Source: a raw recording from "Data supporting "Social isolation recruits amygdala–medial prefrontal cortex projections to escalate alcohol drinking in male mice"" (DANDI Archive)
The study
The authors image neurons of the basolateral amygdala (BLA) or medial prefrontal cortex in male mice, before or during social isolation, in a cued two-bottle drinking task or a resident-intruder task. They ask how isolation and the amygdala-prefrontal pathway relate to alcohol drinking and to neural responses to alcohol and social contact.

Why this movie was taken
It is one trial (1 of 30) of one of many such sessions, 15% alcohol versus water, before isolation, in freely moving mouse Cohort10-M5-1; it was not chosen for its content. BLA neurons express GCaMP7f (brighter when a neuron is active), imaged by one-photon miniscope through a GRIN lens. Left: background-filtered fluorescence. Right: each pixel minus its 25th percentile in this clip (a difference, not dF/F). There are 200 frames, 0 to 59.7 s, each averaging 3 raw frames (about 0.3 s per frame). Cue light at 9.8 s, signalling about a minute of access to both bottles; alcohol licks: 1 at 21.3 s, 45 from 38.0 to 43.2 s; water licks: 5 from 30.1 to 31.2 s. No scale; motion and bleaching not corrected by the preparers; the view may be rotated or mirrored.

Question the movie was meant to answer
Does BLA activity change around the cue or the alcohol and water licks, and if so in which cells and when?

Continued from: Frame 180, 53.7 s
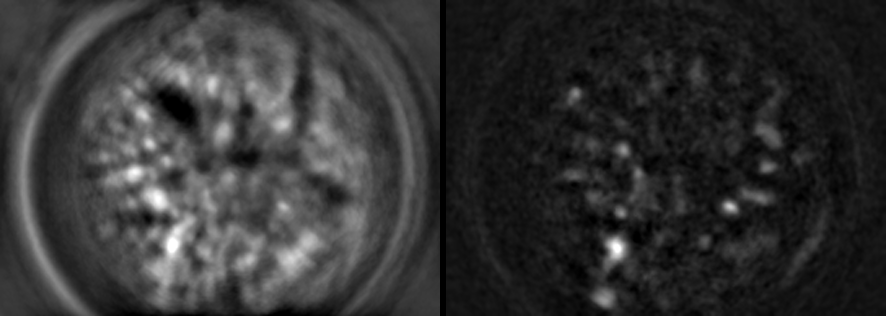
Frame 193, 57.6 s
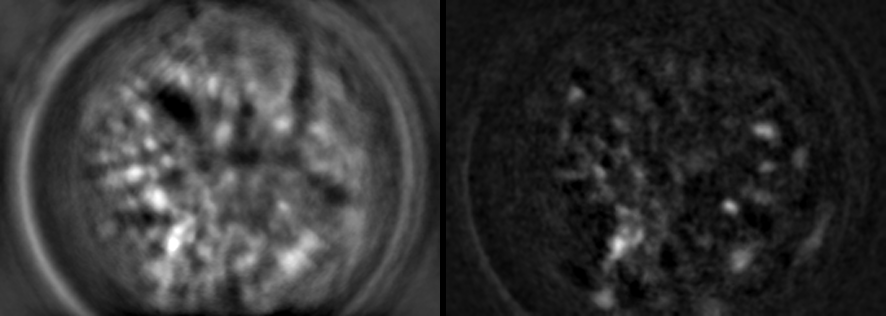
The amygdala's dominant post-drinking neuron declines slowly, 11 to 14 s after the last alcohol lick, while neighbours that were active at the start of the trial come back. The late cell on the densely labelled side loses only about a fifth from 55.2 to 57.6 s, consistent with slow calcium clearance or gradually slowing spiking. On its flank, signal grows from about 54.5 to 55.5 s and becomes a distinct patch by 57.6 s. This patch lies where the main cluster was bright at 0.0 s, and it grows over several seconds, so probably one or more of the same cells are active again, although tissue shift at 57.6 s may blur its outline.

On the sparsely labelled side, a broad signal strengthens from about 53.7 s into a distinct patch, probably one or more newly active cells. One cell farther out rises again at 54 s, and the compact cell fades until about 56 s and then recovers, so bleaching or a field-wide focus change explains these changes poorly.

The spots beside the large dark gap and at the densely labelled side's edge persist, supporting real activity. So long after licking, ongoing turnover or movement is a simpler explanation than taste.

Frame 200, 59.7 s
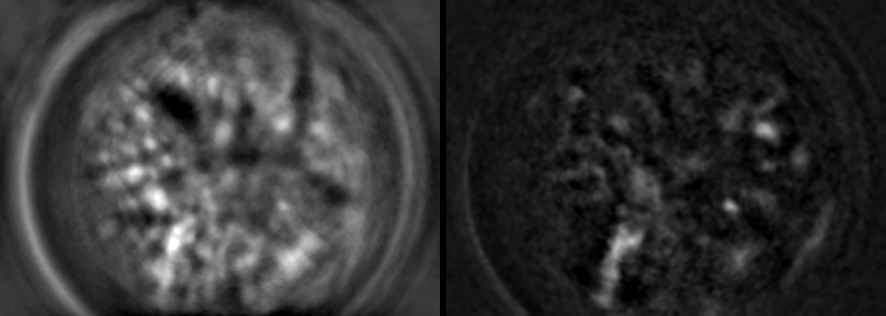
The amygdala ends the trial still trading activity among a few neurons, 14 to 16 s after the last alcohol lick. The late cell on the densely labelled side remains clearly active. The patch on its flank, where the main cluster was bright at the start, is a distinct lobe by 58.2 s, which supports an overlapping active cell. From 58.5 s a strip fills in toward the spot at that side's edge. Its brightening middle lies where the main cluster's close neighbour was bright at the start, and that position has risen and fallen separately from the late cell during the trial. The strip is therefore better read as a row of cells active at the same time than as one calcium-filled dendrite. The dark border beside it suggests that displacement sharpens its outline.

A diffuse mid-field patch also strengthens from 59.1 s, less certainly neuronal. On the sparsely labelled side, the broad patch fades slightly and the compact cell dims only a little.

Across this trial, the largest joint rise came before the first lick, and only small subsets changed around drinking. Similar turnover preceded the cue, so lick or alcohol coding needs repeated trials.

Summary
The basolateral amygdala links cues and outcomes to value through projection neurons restrained by local interneurons. GCaMP7f reports their recent spiking, but here it does not separate the two types. Throughout the minute, neurons switched on over about 1 to 3 s and then faded slowly, often over more than 10 s, so rises mark activity better than brightness does. Before the cue, an elongated cell peaked at 4.5 s and then tapered. From about 1 s after the cue at 9.8 s, at least ten cells rose nearly together (11 to 13 s). A stronger joint rise followed from 16.5 to 20 s, before the first lick. A cell beside the central neuron began to rise at 29.4 s, before the water licks, and peaked at 31.5 s. Two neighbours rose before the long alcohol bout (from 34.8 and 36.6 s), and others joined as it ran (37.8 to 42.9 s). Afterward, one cell on the densely labelled side dominated from about 48.6 s and remained active at 59.7 s. The tissue moved by only a small fraction of a cell's width.

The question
The movie answers this partly. Activity did rise after the cue and before licking: signal over all cells climbed by about a quarter by 13.5 s and by about half by 20.4 s. The second rise was larger than expected if cells varied independently; the first could be chance overlap. Neither is time-locked to a lick, so approach, expectation or arousal are likelier drives than taste; in rats, basolateral amygdala firing to reward cues follows approach behaviour more than cue identity (PMC4961864). No population-wide rise followed any lick. A slender cell rose about 1 s after the single alcohol lick, but it had also risen at 5 s. The clearest water candidate and two other cells began rising before the first water lick. In the alcohol bout, two cells starting at 38.7 and 39.0 s are the best drinking candidates. Similar single-cell rises preceded the cue, so one trial cannot separate coding from turnover or movement.

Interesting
1. Single cells faded for many seconds after a rise, with decay times mostly around 10 to 15 s and in many cells nearly exponential. This could be slow calcium clearance or indicator effects, since strong, long GCaMP6m expression broadened calcium events in cultured neurons (PMC9699699), or falling but persistent firing, which some rat basolateral amygdala cells show for minutes after a stimulus (PMC9638002). Confidence in the slow fading is high, in its cause low. Electrophysiology in the same cells, or comparing decays with expression level, could test it.

2. The joint rise from 16.5 to 20 s spread from the densely labelled side to mid-field and ended before the first lick, which could signal approach or commitment to drink. Confidence is good for the timing, low for the meaning. Aligning all 30 trials to tracked approach, including approaches without licking, would test it.

3. The lobe and strip bright at 59.7 s lie where the main cluster and its close neighbour were bright at 0.0 s. The same cells probably became active again, but separately (from about 55 and 58.5 s), not as one group. Confidence is moderate for the match in place. Registering cells across trials and comparing co-activity with shuffled data would test whether they form an ensemble.

